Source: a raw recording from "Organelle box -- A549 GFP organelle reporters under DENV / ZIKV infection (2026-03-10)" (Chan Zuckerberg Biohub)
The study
Live A549 human lung adenocarcinoma cells, each well carrying one GFP-tagged organelle marker, were imaged in 3D on a spinning-disk confocal in two uninfected wells, a dengue-infected well and a Zika-infected well per marker. This file is one field of the dengue well C5. Left: GFP-tagged G3BP1, a marker for stress granules, as the archive's maximum projection. Right: one plane of label-free phase reconstructed from brightfield. Both are grey, 0.353 µm per pixel, each panel about 210 µm wide.

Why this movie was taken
It is one of 16 dengue fields with this marker (16 Zika and 29 uninfected fields also exist), part of a collection following organelle reporters during infection. It was not chosen for what it shows and may be uneventful. There are only 4 frames, at 0, 6, 12 and 18 h after the first frame; filming began a few hours after virus was added, dose not given. No channel reports which cells are infected. Cells can move, divide or detach unseen between frames. The projection may not span the cells' depth; display uses gamma 0.7, bright parts can saturate, and bleaching, drift and focus are uncorrected. Fields of one well may overlap and are not independent replicates.

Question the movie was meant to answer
Do G3BP1 distribution and brightness, and cell shape, number and phase texture, change over 18 h in a dengue-exposed well, and in which cells?

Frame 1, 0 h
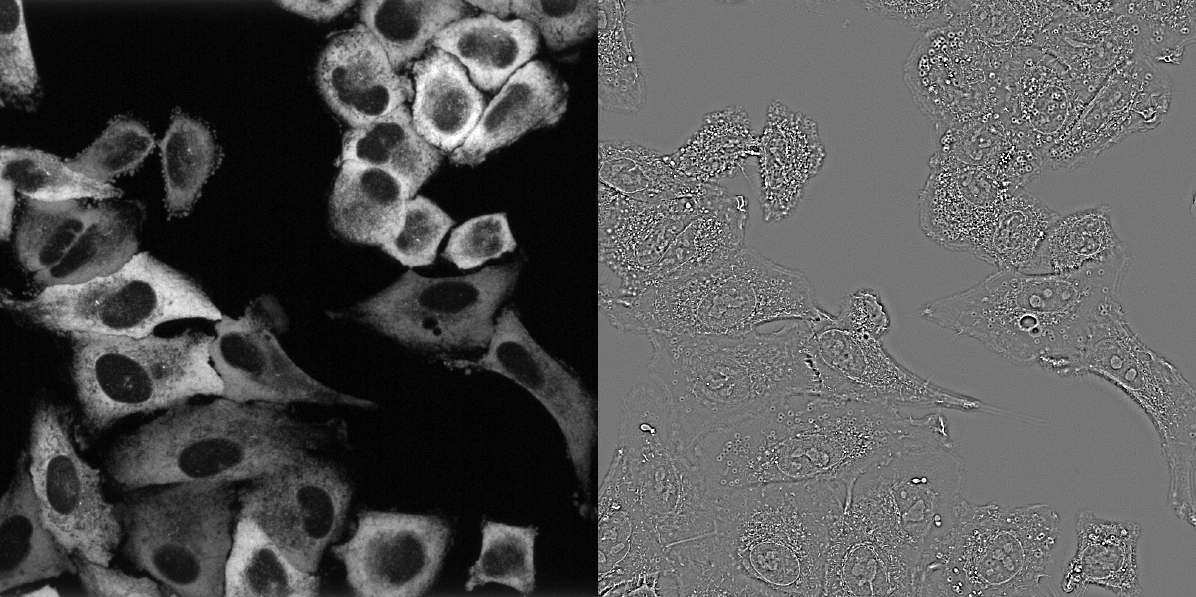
These A549 lung epithelial cells carry GFP-tagged G3BP1, an RNA-binding protein that is normally dispersed in the cytoplasm. When stress stalls translation, often through eIF2α phosphorylation, mRNAs leave ribosomes and G3BP1 condenses with them into stress granules. Dengue replicates its RNA on remodelled ER membranes and can trigger double-stranded RNA sensing, yet in other work flaviviruses often suppress granule assembly, and dengue's noncoding RNA can bind G3BP1. The time course asks which outcome appears here, though a cell without granules could be uninfected, early in infection or suppressed.

At this point, a few hours after virus addition, G3BP1 is overwhelmingly dispersed: it fills the cytoplasm and is largely excluded from nuclei, with small dark gaps where organelles or vesicles probably displace it. A few cells hold one or two tiny bright puncta near the nucleus, too sparse to indicate a stress-granule response. Reporter level varies severalfold between neighbours, which probably reflects expression and cell thickness rather than infection.

Most cells are spread and attached, with visible nucleoli and vesicle- or droplet-rich cytoplasm. Two neighbouring cells have spiky, apparently retracted margins, and a small rounded, dim body beside a tapered cell may be a dying cell or fragment. One cell appears binucleate, or is a closely apposed pair.

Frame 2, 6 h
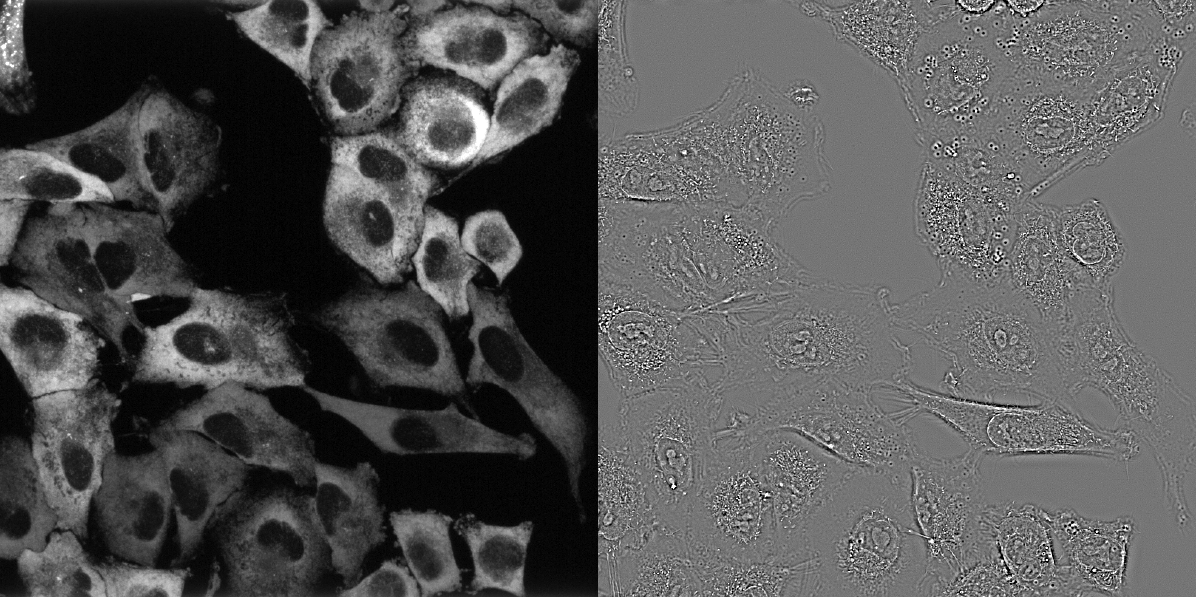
Six hours on, the cells have mostly migrated and spread, and G3BP1 remains dispersed through the cytoplasm in nearly all of them, so there is no field-wide stress-granule response. A few cells keep isolated perinuclear puncta. The exception is a cell cut off by the upper-left border, diffuse at 0 h, which now carries many bright foci. It could be assembling stress granules, but too little is visible to exclude aggregates or a retracting cell, and its infection status is unknown.

The two spiky cells have probably re-spread into the broad, thin-edged pair now at that site, so their earlier retraction looks reversible, not a sign of death. The neighbouring paired nuclei are separated by a thin line, seen in phase here and at 0 h, so two closely apposed cells are likelier than one binucleate cell. A cell entering at the top has a nucleus in two apparent lobes yet only dispersed G3BP1; A549 nuclei are often irregular, so this need not mean damage. In the upper cluster, one rounded cell has a smooth G3BP1-bright crescent, probably thicker cytoplasm beside its nucleus. Dispersed G3BP1 fits uninfected cells, early infection or viral suppression of granules equally well.

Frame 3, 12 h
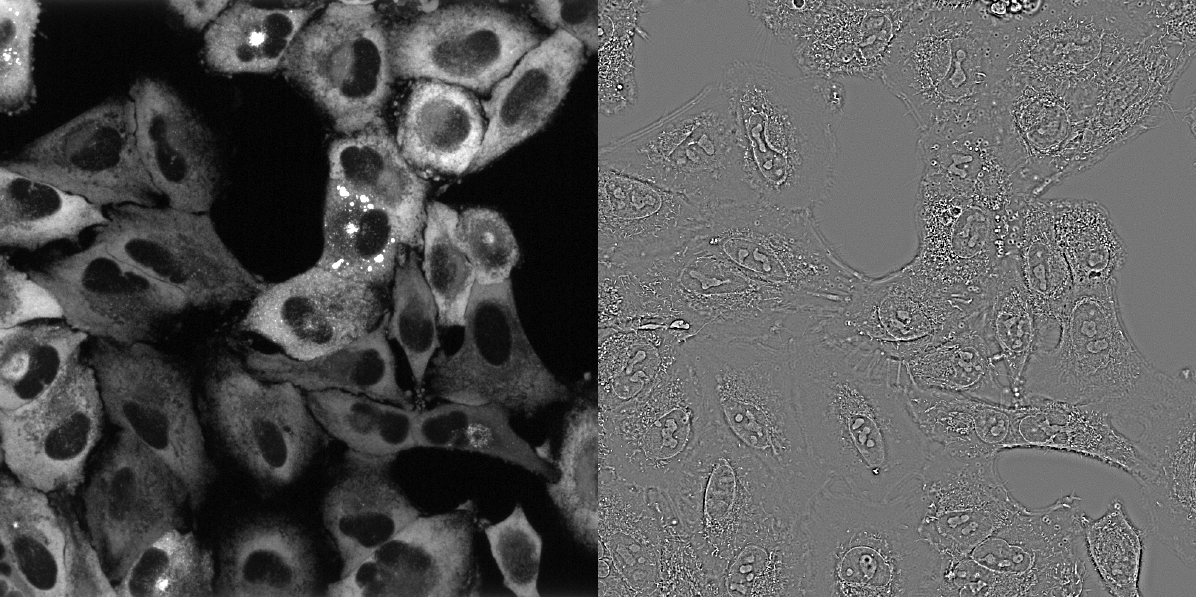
G3BP1 has now condensed in about seven cells, while most keep it dispersed. The clearest case is the lower cell of the pair below the upper cluster: diffuse at 6 h, it now has many foci around its nucleus, the largest 3 to 4.5 µm across, big enough to be fused clusters. Its cytoplasm is somewhat dimmer, as expected if the foci draw on the dispersed pool, although thinning would look similar. Scattered, multiple foci fit stress granules assembling on mRNAs released from stalled ribosomes. The cell at the upper-left border still has foci.

Other cells gather G3BP1 at one place beside the nucleus: a compact clump in a cell at the top and another at the bottom, a ring in a left-border cell, a loose cluster of fine puncta in a spindle cell at lower right, and a small central spot in the rounded cell to the right. In the left-border, bottom and spindle cells it lies in granular, organelle-rich cytoplasm, so it may be aggregate, fused granules or protein held among crowded membranes.

Immediate neighbours of the granule-bearing cell remain mostly diffuse, so the trigger seems to act cell by cell. Sensing of viral RNA could do this, but so could unrelated stress, and six-hour gaps would miss transient granules.

The bright crescent has evened into a perinuclear rim, supporting thickness rather than condensation.

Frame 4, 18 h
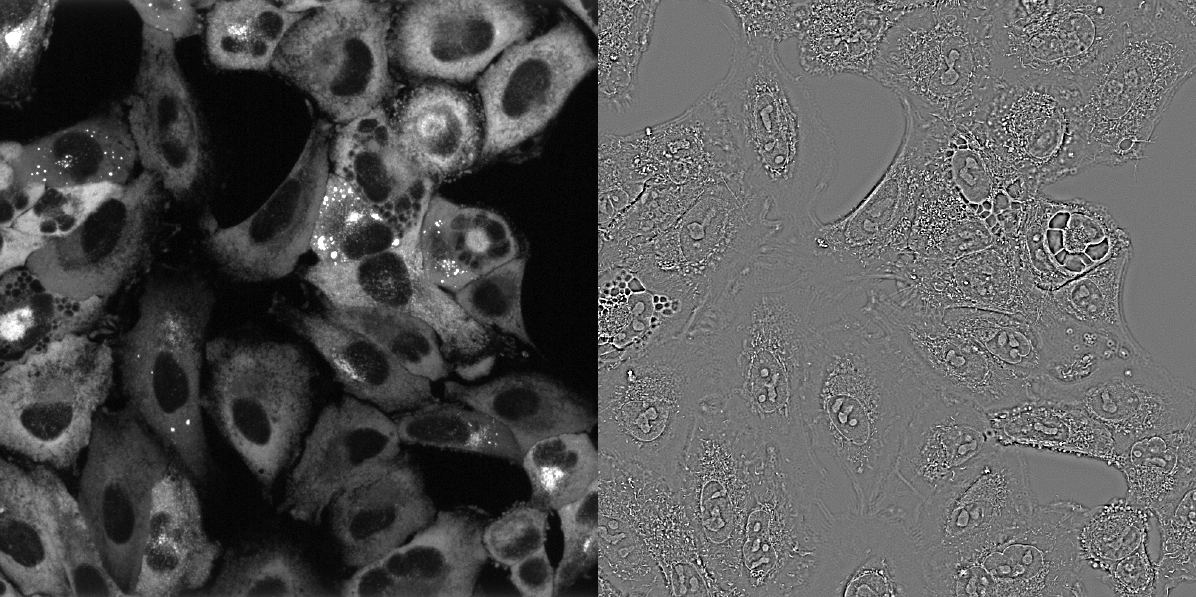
Some cells now show severe, cell-specific remodelling: fluid-filled vacuoles, about 1 to 7 µm across and not evident at 12 h, crowd the cytoplasm of a left-border cell, a cell above the granule-bearing one and the small rounded cell to its right. G3BP1 is excluded from these vacuoles, which phase shows as smooth, sharply bounded compartments. Swollen ER is a plausible source, since Zika causes paraptosis-like vacuolation with ER changes in muscle cells [PMC7508361], but endosomes could look alike.

Condensation has also spread, to roughly a third of cells. The granule-bearing cell appears to keep its foci, and an upper-left cell, diffuse at 12 h, now carries scattered foci that fit stress granules. Foci also lie in dimmer cytoplasm beside the small vacuolated cell. That cytoplasm has its own nucleus and probably belongs to its elongated neighbour; no G3BP1 border separates them, so overlap, engulfment or fusion is possible. In the left-border and rounded cells, G3BP1 had gathered beside or near the nucleus by 12 h, and these masses have enlarged as vacuoles appeared. The cell above the granule-bearing one is vacuolated without clear foci, so one need not cause the other.

Not every mass grows: the compact clump in the top cell has loosened into smaller puncta, and the one at the bottom apparently has too, which argues against wholly inert aggregates. The former crescent cell has gained a bright ring beside its nucleus. Most cells remain spread with dispersed G3BP1. Infection could explain this patchiness, but no channel identifies infected cells.

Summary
G3BP1 normally stays dispersed in the cytoplasm. When translation stalls, it can condense with released mRNAs into stress granules. In other work, dengue 4 arrested translation in A549 cells through PKR, with eIF2α phosphorylation rising only after 12 h and peaking at 24 h [PMC10653888], yet dengue 2 raised no granule response in HuH-7 cells [PMC4081823]. At 0 h nearly every cell here kept G3BP1 dispersed, with only isolated puncta. By 6 h cells had migrated and spread, including the two previously spiky ones, and only a border cell carried many foci. At 12 h one cell below the upper cluster had formed large scattered foci, while several others held juxtanuclear clumps, rings or clusters. By 18 h roughly a third of cells contained foci or masses, and large vacuoles had appeared in at least three. The granule-bearing cell apparently kept its condensates, although turnover between frames was unseen, and the top cell's clump had loosened. Most cells remained attached with dispersed G3BP1. The late, patchy onset would fit infection advancing at different rates in individual cells, with sensing of viral RNA as a possible trigger.

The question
The movie answers partly. G3BP1 distribution changes clearly in a minority of cells, in one border cell by 6 h, in about seven at 12 h and in more at 18 h. Three uninfected fields, from two wells, show neither multi-focus cells nor such vacuoles through 18 h, whereas another dengue field shows both and a Zika field shows many foci. This favours an effect of virus exposure over filming stress, but wells are few. Typical displayed G3BP1 brightness within cells falls by about 20% here and 18 to 28% in the other two infected fields, against 2 to 7% in the uninfected ones; recruitment into foci, lower expression or thinning could contribute, and bleaching and saturation are uncorrected. Cells and their spread margins cover about 55% of the field at 0 h and 89% at 18 h, and cover also rises in uninfected fields. Nuclei in view increase from about 30 to 40, but division and migration cannot be separated, and no widespread cell loss is evident. Phase texture changes most at 18 h, when vacuoles appear. The frames show which cells respond, not which are infected; that needs a viral marker.

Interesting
1. G3BP1 condenses in two patterns: scattered foci and juxtanuclear masses (12 and 18 h). The distinction is fairly clear; its meaning is not. The masses could be fused granules, misfolded reporter or protein gathered near viral replication membranes; the loosening of the top cell's clump argues against a wholly inert aggregate. Poly(A) RNA, eIF3 and dsRNA staining, FRAP, and cycloheximide, which dissolves typical granules, would separate these.

2. Vacuoles arise within six hours in only some cells. In the left-border and small rounded cells a G3BP1 mass was already present at 12 h, before the vacuoles; a third cell vacuolates without clear foci. Their appearance is clear, but ER swelling or a paraptosis-like process is speculative. ER and endolysosomal markers, dextran uptake and viral-antigen staining would test this.

3. Juxtanuclear masses sit against indented or lobed nuclei, but the top cell's nucleus was already lobed at 6 h, before its mass, and uninfected fields contain lobed nuclei too. Pre-existing shape is therefore the simpler reading, with the mass occupying a hollow already there. DNA, lamin and viral NS4B imaging in 3D, every 15–30 min, would show whether any nucleus deforms after a mass forms.

